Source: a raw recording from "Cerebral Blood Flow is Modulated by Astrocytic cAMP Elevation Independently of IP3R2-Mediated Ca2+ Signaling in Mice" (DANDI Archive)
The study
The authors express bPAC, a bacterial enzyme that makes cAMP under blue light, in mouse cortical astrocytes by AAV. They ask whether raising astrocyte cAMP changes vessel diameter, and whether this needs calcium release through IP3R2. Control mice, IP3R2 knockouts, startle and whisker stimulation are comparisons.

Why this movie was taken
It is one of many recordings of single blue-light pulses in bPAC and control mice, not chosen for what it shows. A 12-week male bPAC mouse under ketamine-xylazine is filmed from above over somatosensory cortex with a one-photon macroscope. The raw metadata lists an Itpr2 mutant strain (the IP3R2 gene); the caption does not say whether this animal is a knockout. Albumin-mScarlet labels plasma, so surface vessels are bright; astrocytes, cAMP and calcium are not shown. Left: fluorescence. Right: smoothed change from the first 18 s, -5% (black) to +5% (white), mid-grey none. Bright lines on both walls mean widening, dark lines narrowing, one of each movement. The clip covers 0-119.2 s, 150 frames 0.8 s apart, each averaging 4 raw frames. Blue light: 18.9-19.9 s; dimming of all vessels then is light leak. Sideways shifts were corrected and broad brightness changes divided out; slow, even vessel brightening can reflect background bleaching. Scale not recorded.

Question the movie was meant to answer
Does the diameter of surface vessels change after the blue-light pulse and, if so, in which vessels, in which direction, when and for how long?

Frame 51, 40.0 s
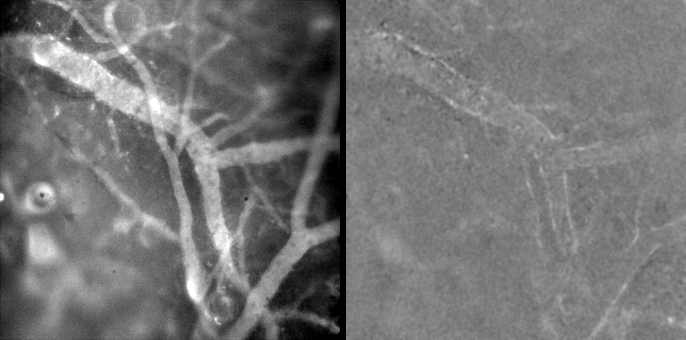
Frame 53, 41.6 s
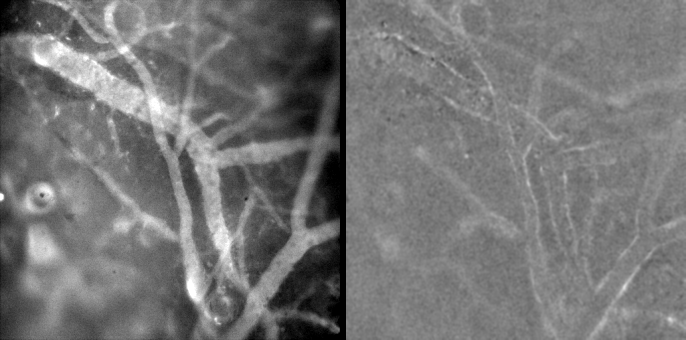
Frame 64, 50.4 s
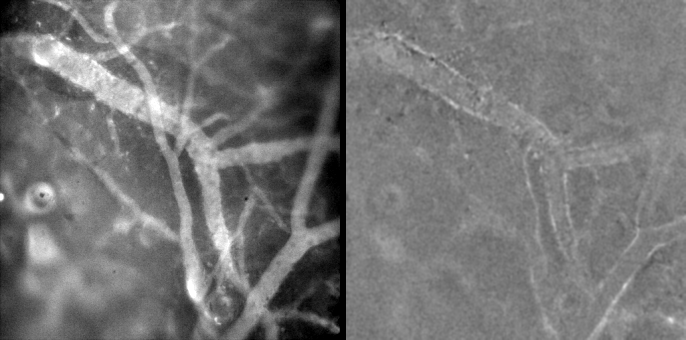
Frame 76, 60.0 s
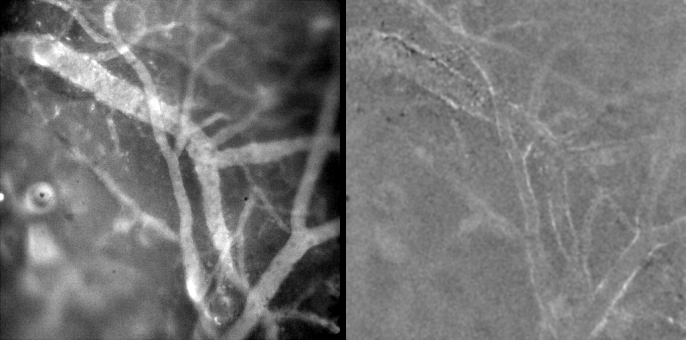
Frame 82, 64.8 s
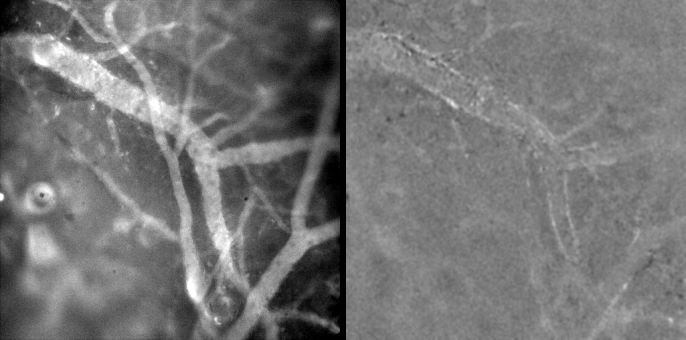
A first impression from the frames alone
After the pulse, the arterial tree swings in synchrony between dilated and near-resting calibre, with abrupt collapses. Seen in frames: paired wall lines are strong at 36.8, 41.6, 47.2, 54.4 and 60.8 s but nearly absent at 40.0, 50.4 and 64.8 s, in separate arterial vessels at once. Some losses take a single 0.8 s frame, while other rises and falls take several seconds. Pre-pulse fluctuations were smaller and briefer. Inference: the stimulus may have pushed the arteriolar muscle into synchronised, irregular vasomotion, or relaxed walls may pass on pressure or breathing waves more strongly. A simple falling dilation would not predict near-complete resets. The mean fades while swings persist, which may separate a slow drive (probably cAMP) from a faster muscle or pressure rhythm.

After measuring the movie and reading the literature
Brain surface arteries swing together, often collapsing abruptly
After a light pulse that is followed by widening of the brain's surface arteries, the arteries in view repeatedly swing back towards resting width together, but swings as large were already present before the light in one of the two views of this single anaesthetised mouse, so they are probably ordinary spontaneous vessel activity riding on the widening.

What could not be tested comes first: no pressure, breathing, EEG, muscle calcium or full-rate frames, and only 18 s before light. The movement is seen; its cause is inferred.

The first reader's observation holds. Arteriole diameters rise 6-9%, then fall by about 3.5-4.3% within one 0.8 s frame at 40.0, 50.4, 58.4, 72.0 and 87.2 s, and in two frames at 64.0-64.8 s. Five of five arteriole sites swing together (r 0.74-0.93); three of three vein sites do not. Sixteen of 36 automatic segments share the mode, with lags within about 0.2 s. The resets at 40 and 50 s are partial; later ones reach baseline.

The idea that the pulse caused the swings is weaker. In the second field of the same mouse the arteries already swing over 7.3% before light, with visible narrowing at 0 and 16 s, and step size does not grow afterwards (1.37 before, median 1.32 after). A different bPAC mouse dilates with smaller fluctuations after light than before (0.75, median 0.50). In both fields of this mouse the 21-39 s plateau is no noisier than baseline, and the fields' swings share no pulse-locked timing. Against this reading, the main field goes from 1 to 18 steps over 2%, and step RMS doubles at 39-60 s; only 12-13% of later 18-s windows are as quiet as its pre-pulse window. Enlargement is therefore seen in one of three dilating fields. Controls lack such swings, but none of their segments dilated and arterioles may not have been sampled, so they say little.

The likeliest account is spontaneous coordinated arterial vasomotion, or a shared neural or autonomic drive, on a slow dilation (about 70%). Range and arterial restriction resemble reported vasomotion; a model with synchronised abrupt constrictions and irregular flow under similar anaesthesia is nearest.

Processing: widths come from the fluorescence panel, not the difference panel, and use local half-heights, so background division and contrast cannot create arterial-only swings; shifts are at most 0.06 px. Four-frame averaging blurs drop speed and sets the zero-lag limit. A 5 Hz raw rate could alias a heartbeat near 300/min; amplitude and irregularity argue against it, but averaged frames cannot exclude it. The excerpt omits the raw frames before 231 and after 830, which would give a longer baseline and decide whether swing size changes.

The source paper was not retrievable. Practical lesson: in this mouse, sites in one field are not independent samples.

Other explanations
1. The pulse or dilation sets off or enlarges the swings: about 15%. For: main field (1 to 18 large steps, RMS 0.99 to 2.02). Against: 156 unchanged (pre 1.37, post median 1.32), 187 smaller after (0.75 to median 0.50); plateau not noisier; no pulse-locked timing.
2. Purely passive pressure, gasp or breathing waves: about 9%. For: zero lag, some drops in one frame. Against: 4-5% steps seem large for passive change (general knowledge, not measured), no displacement, veins unmoved. No physiology record, so not excluded.
3. Aliased heartbeat or breathing: about 5%. Raw rate 5 Hz; 250-350 beats/min under ketamine-dexmedetomidine in another study, so an alias near 0-0.8 Hz is possible and 4-frame averaging would pass the slow part. Against: amplitude, irregular broad spectrum, skewed steps. Not testable on averaged frames.
4. Movement, focus, bleaching or display artefact: about 1%.
5. Direct effect of blue light: cannot explain pre-light swings; the 2 controls are weak evidence.

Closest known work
Nearest: PMC13138759 (opened, passages): model of synchronised ~0.1 Hz arteriolar vasomotion with abrupt transitions from delayed myogenic response, plus speckle flow in ketamine-dexmedetomidine mice that was mostly stochastic with several frequencies. Same: synchrony, abruptness, similar anaesthesia. Left as new here: only that such swings ride on and outlast the dilation after an astrocyte bPAC pulse, in one mouse.
- PMC10487464 (opened, passages): similar plasma label and macroscope, awake mice, astrocyte Gq; arterioles recognised partly by spontaneous diameter dynamics; vasomotion CV unchanged by stimulation. Differs: awake, Ca2+, no synchrony analysis in the passages read.
- PMC10942987 (opened, passages): arterioles, not venules, oscillate near 0.1 Hz in pentobarbital mice; synchrony over 70 um.
- PMC12285523 (opened, passages): 0.06-0.2 Hz arterial oscillations in anaesthetised mice, linked to neural activity.
- PMC11023696 (opened, passages): spontaneous and entrained vasomotion in awake mice.
- PMC7418934 (opened, passages): symmetrical 0.05-0.2 Hz vasomotion, chaotic with NO loss, isolated rat arteries.

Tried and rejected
- Intermittently bright vessel at upper right as a clock for the collapses: weak correlation (-0.29 with diameter at zero lag; at most 0.24 with steps).
- Pulse-locked timing, suggested by first drops at 38.4 and 40.0 s and shared drops at 44.0 and 58.4 s: not supported.
- "Falls are faster than rises": true only of the largest single steps.
- Propagation: no consistent lag.
- Circular selection of segments by their post-pulse swings: repeated with pre-pulse selection; conclusions unchanged.
- Averaging over all segments that widened more than 3%, 24 of 36 in the main field, shrinks the main-field increase to 0.93 before and 1.05 after, because that set includes slowly widening vein segments; reported as a measure against enlargement, not relied on.
- Width fits at 'slimA_up' and 'loop' failed and were discarded. First script failed.
- PCA of controls was dominated by drift and plasma-gap flicker; widths used instead.

